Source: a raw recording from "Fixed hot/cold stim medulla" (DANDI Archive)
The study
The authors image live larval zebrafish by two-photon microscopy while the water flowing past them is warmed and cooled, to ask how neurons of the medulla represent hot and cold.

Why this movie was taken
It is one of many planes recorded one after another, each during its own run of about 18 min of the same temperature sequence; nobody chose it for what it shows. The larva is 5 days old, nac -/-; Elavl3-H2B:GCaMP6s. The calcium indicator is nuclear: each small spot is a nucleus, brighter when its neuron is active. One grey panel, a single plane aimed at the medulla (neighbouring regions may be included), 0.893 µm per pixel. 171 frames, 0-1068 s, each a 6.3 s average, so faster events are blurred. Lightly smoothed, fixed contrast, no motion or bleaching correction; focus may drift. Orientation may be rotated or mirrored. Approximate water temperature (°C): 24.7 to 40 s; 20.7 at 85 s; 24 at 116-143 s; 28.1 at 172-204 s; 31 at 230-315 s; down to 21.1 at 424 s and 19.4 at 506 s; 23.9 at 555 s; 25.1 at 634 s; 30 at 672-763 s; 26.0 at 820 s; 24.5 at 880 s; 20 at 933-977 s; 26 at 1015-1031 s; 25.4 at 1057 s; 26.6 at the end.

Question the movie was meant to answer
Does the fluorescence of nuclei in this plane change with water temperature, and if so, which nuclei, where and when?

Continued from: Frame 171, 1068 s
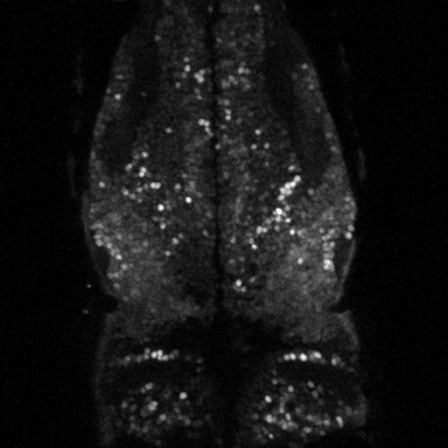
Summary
Hindbrain neurons turn sensory input, probably including skin temperature, into motor commands. Nuclear GCaMP6s reports their firing with a slow decay. Three kinds of change overlapped. First, caudal medullary neurons brightened together in brief bursts (31, 75, 113, 138, 534, 584-590, 904, 1011 s and others), some with smeared nuclei, as expected of swim or struggle bouts; the midbrain row dimmed with nearly every one. These bursts came at steady and changing temperatures, but were rare on the hot plateaus and rode on a raised level in the cold. Second, the imaged depth moved: briefly with bursts, and slowly over each temperature cycle, so that 283 s resembles 728 s more than 126 or 484 s. Third, beneath both, particular nuclei followed the water temperature and repeated it each cycle.

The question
Yes. Lateral cerebellum, probably granule cells, brightens on both sides in all three cold periods (82-94, 402-515, 911-980 s) and is dimmest on both hot plateaus (correlation with temperature about -0.83; -0.91 in frames without caudal activity). Many medial medullary nuclei and a compact caudal group do likewise. One medullary nucleus, beside the nucleus-poor lateral zone, is silent at and above about 24 °C and rises in every cold period (peaks at 94, 458 and 930 s). A smaller warm set, the lateral chain opposite the oblique row, its mirror group and a medial nucleus beside the cerebellum, stays at baseline below about 28 °C, brightens at 195-251 s and 672-710 s, and fades with a lag on cooling. About 142 of 520 measured nuclei follow cold, and 25 warmth, in both halves of the movie. The cerebellar cold preference recurs in two other planes of this fish and in another larva, and similarly placed warm cells recur in the plane nearest this one, so depth drift alone is unlikely to explain them. Whether they sense temperature or follow temperature-driven behaviour is not shown. The oblique row, border clusters and midbrain row are not reliable temperature signals.

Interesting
1. The warm cells differ in time course: the chain and medial nucleus hold through 31 °C, while the mirror group peaks near 251 s and sags in steady heat, and again on the second plateau. This may separate absolute temperature from adapting responses. Confidence is moderate. Longer plateaus at several temperatures, with volumetric imaging, would test it.

2. The oblique row is compact and bright on one side only (101, 283, 553, 1068 s), with a looser scatter opposite. It may contain tonically active cells, and the asymmetry could be functional or come from a tilted plane. I am confident of the asymmetry here, not its cause. Volumetric imaging of several larvae, with an anatomical marker, would test it.

3. Cerebellum-midbrain border clusters flare on both sides just after some caudal bursts (44-50, 88 and 597 s; weakly at 151 s) but not after others (113, 534, 904 s). They may report a particular kind of bout or an eye movement. Confidence in real activity is moderate, in its cause low. Simultaneous eye and tail recording at constant temperature would help.

